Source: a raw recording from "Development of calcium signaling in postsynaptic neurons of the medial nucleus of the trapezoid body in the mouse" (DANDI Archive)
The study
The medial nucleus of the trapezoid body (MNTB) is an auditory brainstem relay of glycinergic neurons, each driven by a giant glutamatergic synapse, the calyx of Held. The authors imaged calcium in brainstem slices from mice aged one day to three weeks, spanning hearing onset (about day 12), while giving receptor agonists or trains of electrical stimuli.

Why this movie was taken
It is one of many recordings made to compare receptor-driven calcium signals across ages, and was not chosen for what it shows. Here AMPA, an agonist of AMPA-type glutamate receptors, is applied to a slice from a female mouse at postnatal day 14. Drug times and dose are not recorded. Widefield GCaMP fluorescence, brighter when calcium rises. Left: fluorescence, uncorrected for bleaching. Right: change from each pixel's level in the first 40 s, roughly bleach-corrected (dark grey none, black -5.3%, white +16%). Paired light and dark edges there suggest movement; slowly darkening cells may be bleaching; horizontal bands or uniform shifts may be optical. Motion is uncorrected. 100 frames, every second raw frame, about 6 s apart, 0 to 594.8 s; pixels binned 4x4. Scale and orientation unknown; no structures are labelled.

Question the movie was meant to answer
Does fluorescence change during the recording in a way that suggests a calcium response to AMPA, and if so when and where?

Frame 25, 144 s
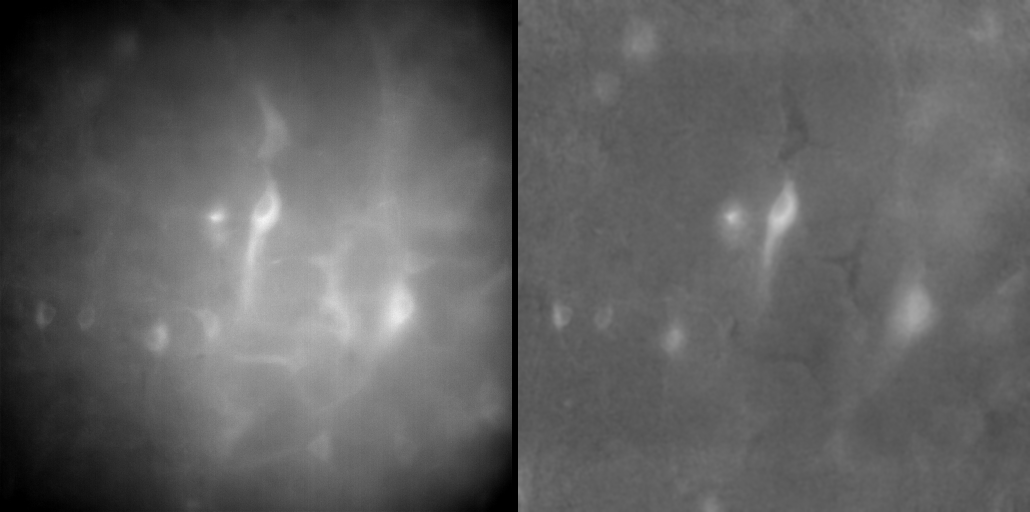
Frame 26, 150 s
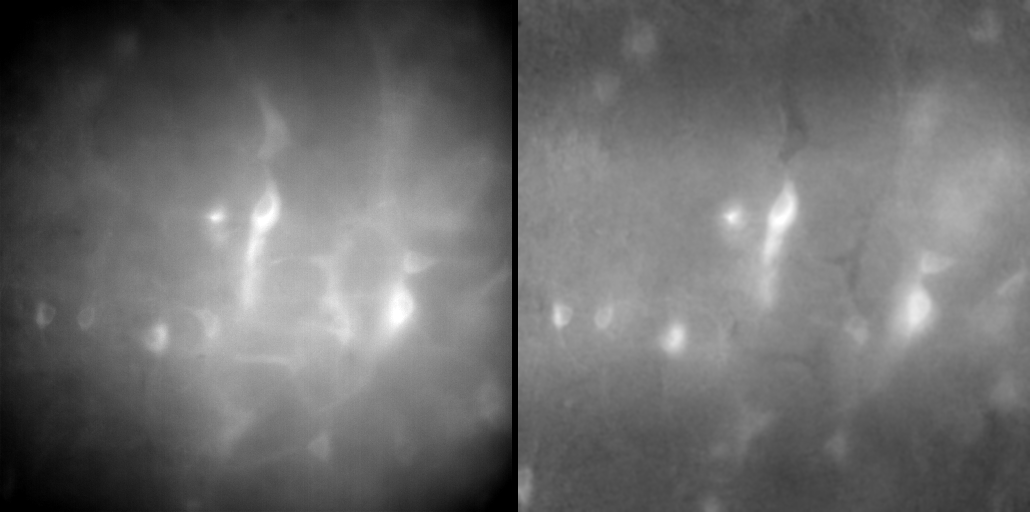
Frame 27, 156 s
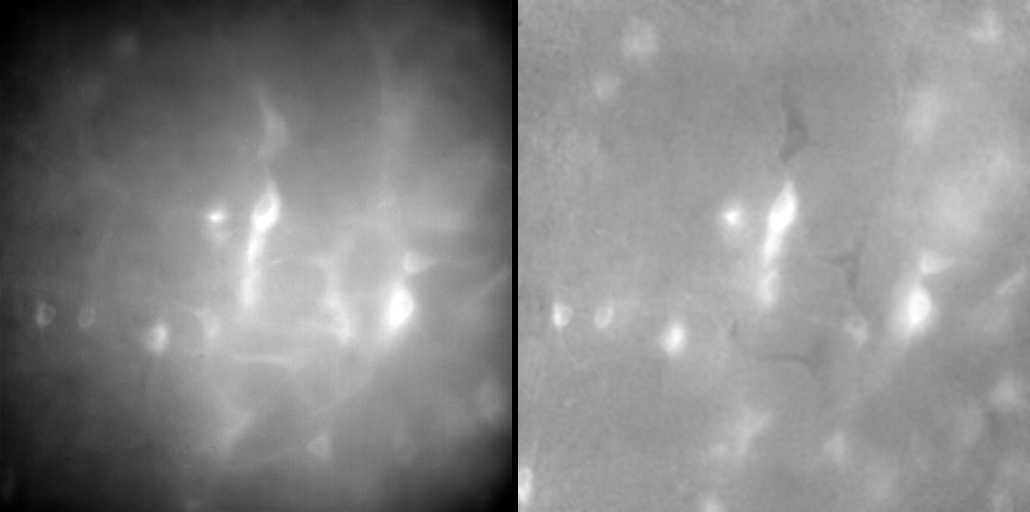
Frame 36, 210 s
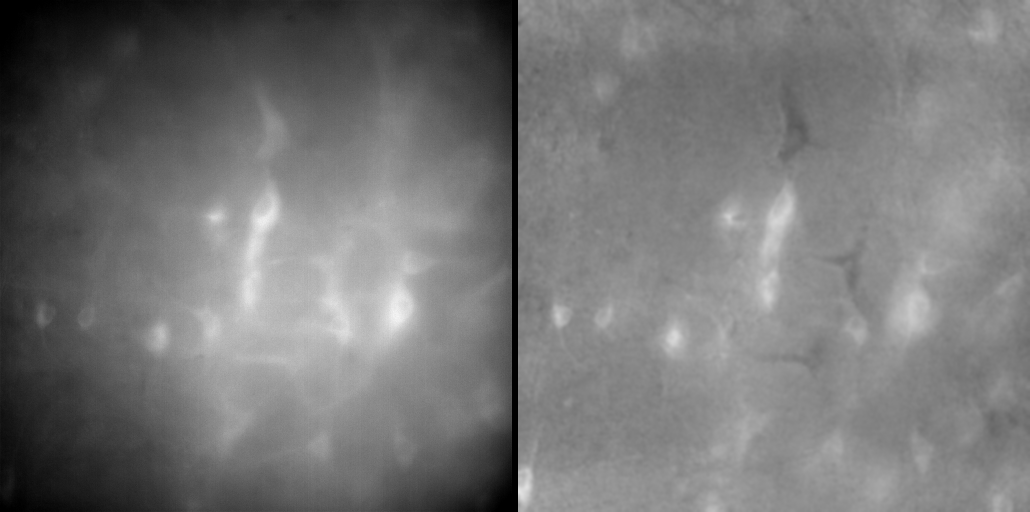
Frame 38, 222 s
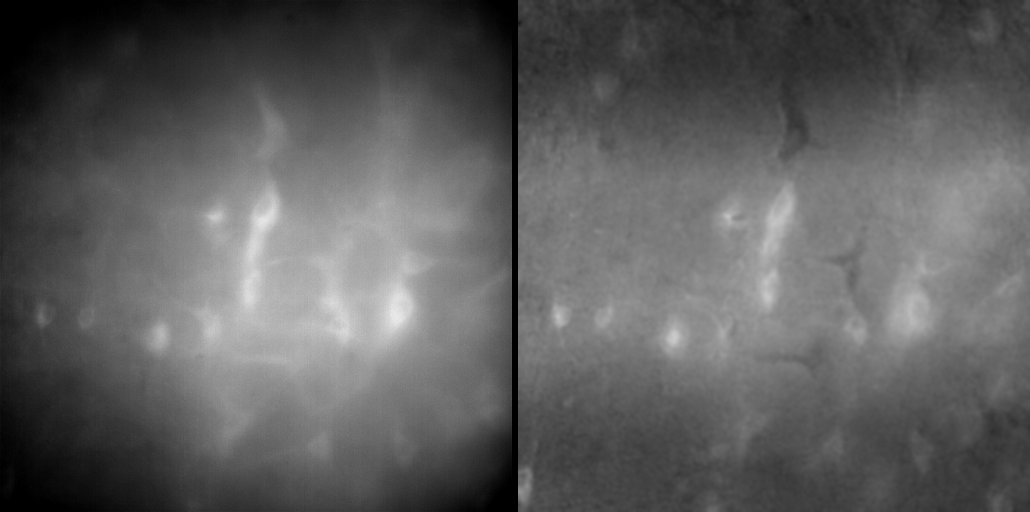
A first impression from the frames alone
Most sharp responders are smaller than the dim cell-sized spaces, which do not respond as distinct cells. In the frames, the structures that rise at 144-168 s are mostly small or irregular and lie beside or around larger, round, dim spaces. Those spaces rise only about as much as the haze. MNTB principal neurons are known to be large and round. If the dim spaces are unlabelled or poorly labelled principal neurons, many responders could be glia, precursor cells with AMPA receptors, or presynaptic structures. The recording would then not be a clean postsynaptic signal. Scale and cell identity are unknown, so this is inference; the large neighbour is the best candidate for a principal neuron.

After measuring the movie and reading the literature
Cells answering AMPA are normal-sized, not unusually small
When AMPA was given, bright cells lit up while larger dark round areas between them did not, but the bright cells are no smaller than labelled cells in the sister recordings, and the dark areas may simply hold too little calcium indicator to show a response.

What cannot be tested comes first: no stain, scale bar or red-label image exists for this slice, so no cell here has a proven identity. The claim that many responders are glia or presynaptic structures rests on their being small. They are not.

The pattern is real in this one movie. Thirteen profiles, chosen because they rise, step up 1.4 to 5.5 percentage points above the haze from frame 25 or 26. None of 12 dim spaces does: their mean excess is -0.14 +/- 0.17, like random tissue. Drift is about one preview pixel at that time, and averaging or binning cannot make a step confined to profiles. Haze could still hide a weak response.

Measured in one way, the 11 measurable responders have a median diameter of 25 pixels on the change image and 28 on the baseline image; the dim spaces have 31. Nine of 11 responders are below the dim median, so the reader was right about relative size, though the difference is modest. But 141 labelled cells in five other movies have a median of 22 pixels, with a 10th to 90th percentile range of 17 to 29.5. On the change image no responder falls below that range; on the baseline image one does. It is the dim spaces that are large: 9 of 12 exceed it.

The simplest account is that the responders are sparsely labelled glycinergic neurons. Several have a darker centre like a nucleus and one has a thick process. The paper's indicator depends on GlyT2-Cre, whose activity is unknown and variable. Eleven of 12 dim spaces are darker than their surround before the drug, so they may hold too little indicator to show a response. That is inference, and one result counts against it: an edge responder without visible baseline contrast still rose by 2.9 points, although some of its pixels are clipped. Four labelled profiles did not respond, and I cannot say why.

Glia are not excluded by size; NG2 cells in hippocampus raise calcium through AMPA receptors. Presynaptic endings are unlikely, because calyces are glutamatergic and the driver is not.

The field is odd. Its elongated and branching profiles are not seen in the five other movies. It may be poorly labelled, or lie at the edge of the nucleus, near reticular neurons of more variable shape and size.

The nearest paper is the source itself, which reports AMPA responses in labelled MNTB cells. What remains new is a description of one sparse field, and the interest is low. A tdTomato image with neuronal and glial stains would decide.

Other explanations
1. Some responders are astrocytes, NG2 cells or other glia (about 8%). For: hippocampal NG2 cells raise calcium through AMPA receptors; Cre activity of the line is unquantified. Against: only size (0 or 1 of 11 below the labelled range) and shape; size alone does not exclude glia.
2. Responders are calyces or other presynaptic endings (about 2%). For: crescents lie beside dim spaces. Against: calyces are glutamatergic and the driver is GlyT2; the crescent bordering dim space C does not respond (-0.3).
3. Dim spaces are labelled neurons that fail to respond (about 5%). For: 4 labelled profiles do fail to respond. Against: 11 of 12 dim spaces are darker than surround.
4. The field is at the MNTB edge or outside it, with another group of glycinergic neurons beside large unlabelled ones (about 35%, compatible with the best explanation). For: shapes unlike 5 of 5 other movies; the caudal pontine reticular nucleus has more elongated and variable somata. Against: the record says MNTB; no landmarks.
5. Artefact (about 1%). For: horizontal bands and drift exist. Against: drift about 1 px at the response; the step is confined to profiles.

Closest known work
Nearest opened: PMC13679670 (most of it read). Same data: AMPA raises calcium in GlyT2-Cre labelled MNTB cells, with variable Cre activity. It does not discuss dim spaces or responder size; what is left as new is a description of one sparse field, with no new biology shown.
PMC5304411 (opened, passages): mouse MNTB soma area 151.9 um2, about 14 um across by my conversion; histology.
PMC12704580 (opened, passages and a long section): MNTB somata homogeneous and rounder; reticular (PnC) somata 8-89 um long, more elongated; no calcium.
PMC3063786 (opened, passages): AMPA-receptor calcium rises in hippocampal NG2 cells; other region, no GlyT2 driver.
PMC9304775 (opened, passages): MNTB single-cell transcriptomes, neurons nearly homogeneous; no agonist imaging.
PMC8222826, PMC12672973 (search results only, not opened): AMPA receptors in NG2 glia of hippocampus and cerebellum.

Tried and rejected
My first size comparison used different methods in the main and other movies; replaced by one method in all six. Caveats: responders and dim spaces in the main movie were picked by hand, cells in the others automatically, and defocus widens profiles. In the automatic count the main movie gave only 1 dark blob, missing visible ones, so the hand outlines were kept. Responder fractions in other movies are unreliable: 0 of 21 bright blobs passed in the P8 movie although the field rose 9%, because bright cells fade and tissue drifts. Contrast against response in 400 random discs: weak positive correlation, rho 0.24, which includes the responders and so proves little. Processing: the main size and silence results use the left-panel fluorescence (inverted display values) as well as the right panel. Averaging 5 peak frames, binning and smoothing could blur small processes and enlarge profiles but not create the step. Uncorrected haze lowers every apparent dF/F and could hide a weak response in a dim space. No paper found on glial labelling in this line or AMPA calcium in MNTB glia, by title and abstract search only.

